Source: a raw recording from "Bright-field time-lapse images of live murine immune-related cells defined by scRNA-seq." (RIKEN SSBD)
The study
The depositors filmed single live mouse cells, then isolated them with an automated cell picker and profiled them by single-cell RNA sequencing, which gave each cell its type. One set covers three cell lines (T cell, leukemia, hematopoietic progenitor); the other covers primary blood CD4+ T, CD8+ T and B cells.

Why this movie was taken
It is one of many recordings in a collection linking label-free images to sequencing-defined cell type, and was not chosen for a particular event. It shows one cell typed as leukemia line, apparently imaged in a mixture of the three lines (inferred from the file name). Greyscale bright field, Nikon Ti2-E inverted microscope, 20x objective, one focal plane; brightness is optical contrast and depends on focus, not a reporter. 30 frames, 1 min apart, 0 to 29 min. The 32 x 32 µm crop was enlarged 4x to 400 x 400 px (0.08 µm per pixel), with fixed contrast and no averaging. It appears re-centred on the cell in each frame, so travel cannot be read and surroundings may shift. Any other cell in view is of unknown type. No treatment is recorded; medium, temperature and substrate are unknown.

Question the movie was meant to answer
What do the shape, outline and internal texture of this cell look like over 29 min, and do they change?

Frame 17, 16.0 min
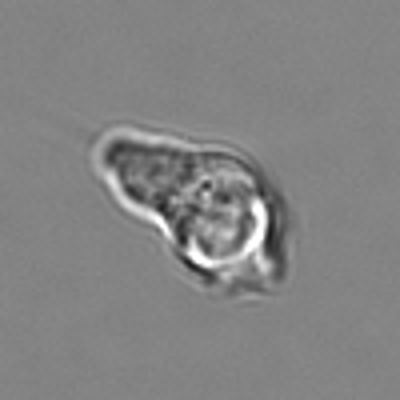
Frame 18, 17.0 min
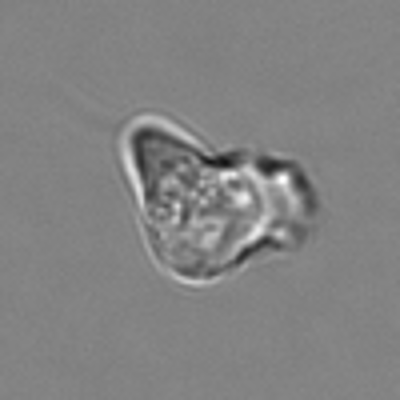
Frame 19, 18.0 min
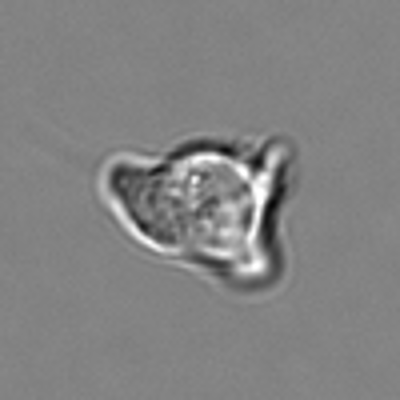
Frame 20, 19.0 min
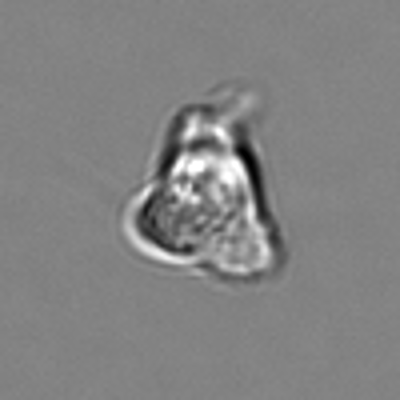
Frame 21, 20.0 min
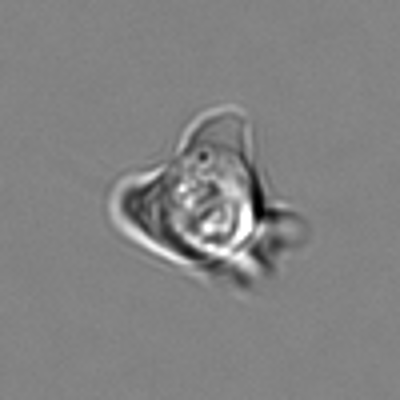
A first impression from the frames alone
An anchored rear survives full collapse of the front, and its release coincides with a turn of about 130 degrees. Seen: the rear edge stays within about 1-2 µm on the dish at 16-22 min (notes' measurement from dish texture) while the front swings, splits and collapses at 21 min. The trailing lines fade to a stub, then line and bulge are both absent at 23 min, when the cell moves along a new axis. Known: in neutrophil-like cells a strong myosin-rich rear resists reorientation. Inference: mechanical release of the rear, rather than front choice, may have permitted the turn. Unexplained: a new protrusion already appears at 22 min while the old rear is still attached, so release could be a consequence of the turn.

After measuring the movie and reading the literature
Sharp turn around an almost fixed cell rear
In one crawling mouse leukemia cell the rear stayed at one spot on the dish while the front collapsed, and the new front was already out before the cell left that spot; a second cell made a similar turn with fibres still trailing from it, so these two events do not show that letting go of the rear is what permits a turn.

What cannot be tested comes first. Whether rear release causes or permits a turn needs adhesion and myosin labels, faster frames or detachment by experiment; none exists here. I can only compare order and coincidence in 2 events, in 2 of 6 cells viewed.

In the main cell, placed in the frame of the dish by background texture, the rear holds its place at 16-20 and 22 min (SD at most 0.3 um) while the front swings, splits and collapses at 21 min. A thin line trails from it, clear to 20 min and gone beyond 3 um by 22 min. The cell, stalled since 13 min, then leaves on an axis 110-155 deg from its earlier one.

The reported timing of release is wrong in part. Heading had changed by 22 min with the rear edge in place. At 23 min the old rear spot is still at the cell margin, the bulge is present, and the new front is 12.7 um away. What withdraws at 22-23 min is mainly the former front. The spot is vacated at 24 min. Order of occupancy thus goes against release first, but occupancy is not attachment.

Two comparisons agree. An earlier rear release in the same cell (10-12 min) brought no sharp turn. In plate4_77 a cell with a fibre-bearing rear rounds up at 17 min and its axis goes from 125 to -7 deg by 19 min, with fibres visible at 17-25 min.

Several measurements count against my reading. The main cell's distal line vanished before its body turned, so fibres split 1 to 1 between the two events. In plate4_77 the uropod is hidden at 17-18 min, reappears about 4 um away and drifts on, and one registration link is weak though independent pairs agree.

Could handling of the data have made this? There is no projection or averaging. Re-centring is undone by registration. The single focal plane can hide thin lines, chiefly at 21-22 min, and one-minute sampling can hide release and re-attachment. Neither would create the turn or the fixed rear edge.

The most probable account is re-polarisation after front collapse, around a rear site left afterwards (0.65); release as permission remains possible (0.2). The record says nothing of this, and no paper was found. The nearest opened, PMC2808253, shows T cells with tails attached while the body moves on, and frequent turning without a stable uropod. What is left is a modest two-event description, not a mechanism.

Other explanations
1) Mechanical release of the rear permits the turn (first reader): about 0.2. For: the line beyond 3 um is gone by 22 min, about 1 min before the body turns, and a site can be occupied without being attached. Against: site still occupied at 23 min with the new front out; fibres visible through the plate4_77 turn; the 10-12 min release gave no sharp turn. Not excluded.
2) One common cause, global contraction or rounding, produces both loss of hold and turn: about 0.3 as a contributor (overlaps with the best explanation). For: both turns follow rounding (21 min; 17 min in plate4_77). Against: fibres outlast the rounding in plate4_77. Contractility unmeasured.
3) Imaging or registration artefact: about 0.05 for the fixed rear and the turn; about 0.25 for the timing of line loss, since defocus at 21-22 min can weaken a thin line.
4) No adhesion, the rear merely idle while the front failed: about 0.3 for the word 'anchored'. Bright field does not show adhesion; trailing lines and swinging about a fixed point favour attachment.

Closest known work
Nearest: PMC2808253 (passages opened). T-line cells with ROCK inhibition keep a long tail attached to the substrate while the body moves on, then it usually retracts; nocodazole-treated cells without a stable uropod turn often. Same: attached rear in a moving lymphoid cell, rear stability linked to turning. Differs: drug-treated; no collapse and re-polarisation about one rear site. Left as new: only the described sequence in untreated leukemia-line cells, 2 events.
PMC10553818 (passages opened): HL-60 cells stimulated at the back U-turn or depolarise. Same: both routes to reorientation. Differs: optogenetic; rear site not followed.
PMC8595366 (passages opened): myosin II makes the rear refractory; polarised neutrophils often U-turn by steering the old front. Differs: signalling in channels, not mechanical release.
PMC5863766 (passages opened): Dictyostelium starts rear-first in repellent, front-first in attractant, timed at 1 s. Differs: onset of polarity, not a turn.
PMC10431918 (passages opened): CD31 promotes neutrophil uropod detachment. Differs: no test of turning.
PMC3808352 (passages opened): filamin-A loss impairs uropod retraction. Differs: no turning.

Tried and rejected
Travel from crop position: rejected, crops are re-centred; background registration used. View at gain 2 saturated the background and hid the lines; narrow window used instead. Rear extreme along the old axis as release time: rejected at 21 and from 23 min, since it jumps to another part of a rotated cell; distance from the fixed anchor used. Centroid statistics rejected for plate5_55 (residual up to 115 px) and some plate15_76 steps (spurious 26.9 um). plate4_77 not fully linked (rank 28; 25-26 min jump exceeded the search range), so only 13-25 min used. Not run: registration of plate6_14 and plate4_53 (by eye only); fibre contrast in plate4_77 (by eye only); rear position at the later heading change of 28-29 min in the main movie.

